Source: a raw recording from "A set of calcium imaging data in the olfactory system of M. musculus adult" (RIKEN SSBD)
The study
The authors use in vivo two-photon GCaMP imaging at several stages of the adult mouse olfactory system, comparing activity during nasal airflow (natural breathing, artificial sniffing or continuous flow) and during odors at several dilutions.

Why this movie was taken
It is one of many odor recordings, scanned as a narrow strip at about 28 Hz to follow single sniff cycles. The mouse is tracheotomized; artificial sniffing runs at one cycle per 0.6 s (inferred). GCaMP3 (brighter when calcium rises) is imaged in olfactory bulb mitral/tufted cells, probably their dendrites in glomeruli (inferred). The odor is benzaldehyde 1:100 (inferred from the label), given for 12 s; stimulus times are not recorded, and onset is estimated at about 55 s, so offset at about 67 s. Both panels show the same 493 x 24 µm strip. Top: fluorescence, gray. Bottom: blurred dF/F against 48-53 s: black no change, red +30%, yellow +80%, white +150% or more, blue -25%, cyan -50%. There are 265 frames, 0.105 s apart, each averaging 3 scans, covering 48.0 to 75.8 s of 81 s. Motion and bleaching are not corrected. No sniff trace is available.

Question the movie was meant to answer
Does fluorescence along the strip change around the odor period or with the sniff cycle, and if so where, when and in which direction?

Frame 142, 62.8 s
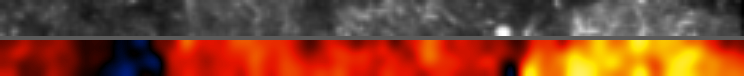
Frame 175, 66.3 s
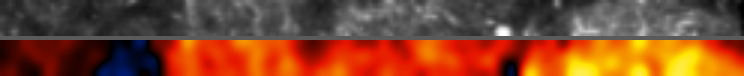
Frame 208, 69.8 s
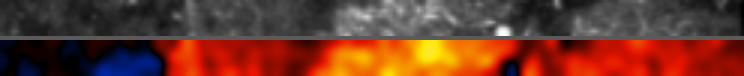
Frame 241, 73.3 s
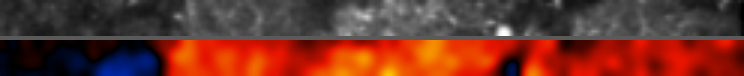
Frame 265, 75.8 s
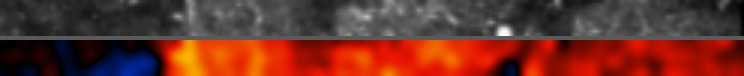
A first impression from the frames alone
Odor offset switches the central neuropil from a modest sniff-pulsed response to a larger, tonic, seconds-long off-response. Seen: the central neuropil sits near 30-34% with sniff swings during the odor. From about 67.2 s it climbs to about 60% by 68.4 s, then fades only to about 34% by 75.8 s, without clear sniff swings. A hot spot weakly visible during the odor becomes the hottest spot afterwards, so the same dendrites probably carry both phases. Raw GCaMP3 brightens in fine processes, while the gap-side neuropil falls. My notes report the same rise in three repeats. Known: off-responses are described as rare around glomeruli. Inference: loss of sniff locking suggests more than release from inhibition, since release alone should enlarge the pulses. Receptor neurons leaving overdrive or antagonism and firing tonically, or recurrent dendritic excitation, would fit better. Saturation of the indicator is unlikely, because other regions went far higher and still pulsed.

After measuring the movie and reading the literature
One odor-processing unit brightens when odor stops
In a mouse's smell center, one patch of nerve-cell branches became about twice as active when a 12-second odor ended and stayed raised for at least eight seconds without its usual sniff rhythm, in all four trials examined, though the rhythm also faded in some other patches.

What cannot be tested comes first. There are no blanks, odor or airflow records, other dilutions or durations, and no receptor-terminal images. The cause is therefore untested, and all four trials are one glomerulus in presumably one mouse. Odor, timing and mitral/tufted origin come from labels and are inferred.

The observation holds. Before odor, central neuropil already pulses by about 9% with each 0.6 s air cycle. During odor its mean builds over about 5 s to a modest plateau with slightly larger pulses. It rises again 12.08-12.28 s after onset in 4 of 4 trials, roughly doubling (63 to 118, 40 to 78, 43 to 101, 51 to 108%), and remains raised when the excerpt ends. The step is several times any step elsewhere in the trace. Central structures do not shift at offset. Normalization and averaging cannot create a local, timed rise, though the exact percentages depend on an unknown black level.

After offset the central pulse falls to 1.5-2.3%, above noise in only 1 of 4 trials, while the method recovers an injected pulse of baseline size. Air cycling continues, because the right glomerulus and gap-side spot pulse in 4 of 4.

Rechecking narrowed the interpretation. Loss of the pulse is not special to the central area. The dim gap loses it in 4 of 4 without an off rise, the left glomerulus loses half or more, and L2 returns to about its pre-odor size. So the rise and the lost rhythm may be two things: a local off-response, and a wider weakening of airflow-driven activity. The first reader's inference of a tonic switch, and of more than release from inhibition, does not follow. My own earlier support for inhibition, opposite movement of neighbors after offset, disappears on detrending (r -0.34 to +0.23). Other points against a clean picture: other3 has 20 rising columns elsewhere and its right area barely falls, and the L2 pattern changes at offset.

I still favor rebound from held-down drive (45%), without choosing receptor or circuit origin. Lingering odor is the strongest rival, since the right glomerulus stays raised with enlarged pulses; valve airflow also remains.

Such responses are known. In PMC8474650, 28 of 500 mitral/tufted glomerular measurements had on and off responses, absent from receptor input. PMC3578271 found off responses in 2% of responding glomerular regions. What remains new in what I read is the long, unpulsed form in one glomerulus. The probable source, Iwata et al. 2017, could not be opened and may show it.

Deciding tests: blanks, an odor trace, receptor-terminal imaging across dilutions, and stopping airflow after offset.

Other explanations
The probabilities here and for the best reading overlap; 2 and 3 are versions of it.
1. Lingering odor passing through a more favorable lower concentration, about 30%. For: the right glomerulus stays raised with pulses of 11-23% against 3-6% before odor, 4 of 4; PMC6597857 blames small post-odor transients on incomplete clearance. Against: central has no pulse; the phase of the right area shifts and then returns rather than drifting one way, inconclusive.
2. Release from lateral inhibition or recurrent excitation in the bulb, about 35%. For: on/off glomeruli in output but not input in PMC8474650. Against: no anticorrelation with neighbors after detrending; inhibition not measured.
3. Receptor neurons leaving overdrive or antagonism and firing tonically, about 20%. For: would remove the pulse. Against: input not imaged; locking also weakens in areas without an off rise; PMC8474650 did not see such dynamics in input, with shorter odor.
4. Valve or airflow change at offset, about 10%. For: central is airflow-sensitive before odor, and the airflow rhythm weakens in central, gap and left together. Against: lasts over 8 s; right and spot still pulse. Needs blanks.
5. Motion, focus, bleaching or display, about 3%. Against: no central shift; other areas fall. A small focus change is not fully excluded, as the L2 pattern changes at offset.

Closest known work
Nearest: PMC8474650 (opened): mitral/tufted output glomeruli by two-photon; 28 of 500 glomerular measurements had on and off responses, 2 off only, not seen in receptor input. Same: glomerular output, on plus off, a minority. Differs: 3 s odors; the passages read do not discuss sniff locking or off phases of many seconds. Left as new: only the detail that this off phase is large, lasts at least 8 s and lacks the sniff pulse.
PMC3578271 (opened): off responses in 3% of responding juxtaglomerular cells and 2% of 91 responding glomerular regions, latency following stimulus length; rebound firing in 4 of 7 odor-inhibited cells. Differs: 2 s pulses, mostly cell bodies, dyes.
PMC4219419 (opened): occasional off-responses in mitral cells, rare in glomerular interneurons, none in almost 1000 external tufted cell-odor pairs.
PMC6597857 (opened): artificial inhalation; post-odor transients put down to incomplete clearance.
PMC3610170 (opened): apparent offset responses from sniff bursts in awake mice; not applicable if sniffing is fixed.
PMC7335155 (opened): receptor-neuron antagonism; excerpts read do not concern offset.
PMC4672005 (opened): dose and adaptation change timing; no off response in excerpts.
PMC7378796 (opened): sniff locking; used for the source citation.
PMC4585128 (opened): no match to the words searched.
Patterson et al. 2013 "odor afterimage" is recalled only, not found.

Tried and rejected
Central shift at offset, duplicate frames and display saturation: rejected. Air cycling stopped: rejected, right and spot pulse at about 1.7 Hz, 4 of 4; weaker airflow is not excluded. Lost pulse as a failure of the method: rejected by injection. Three-scan averaging (0.105 s) is short against 0.6 s and leaves the pulse visible before offset. Anticorrelation as a sign of inhibition: withdrawn after detrending. "Neighbors keep pulsing" as a general claim: withdrawn; true for 2 areas, not the gap. Delayed response to onset rather than offset: not separable without another duration; timing and simultaneous falls favor offset. Residual-odor phase signature: inconclusive.
Processing: the baseline normalization scales but cannot create a local step. Black level is unknown, so percentages are approximate. The excerpt ends at 75.8 of 81 s, so recovery is not seen.

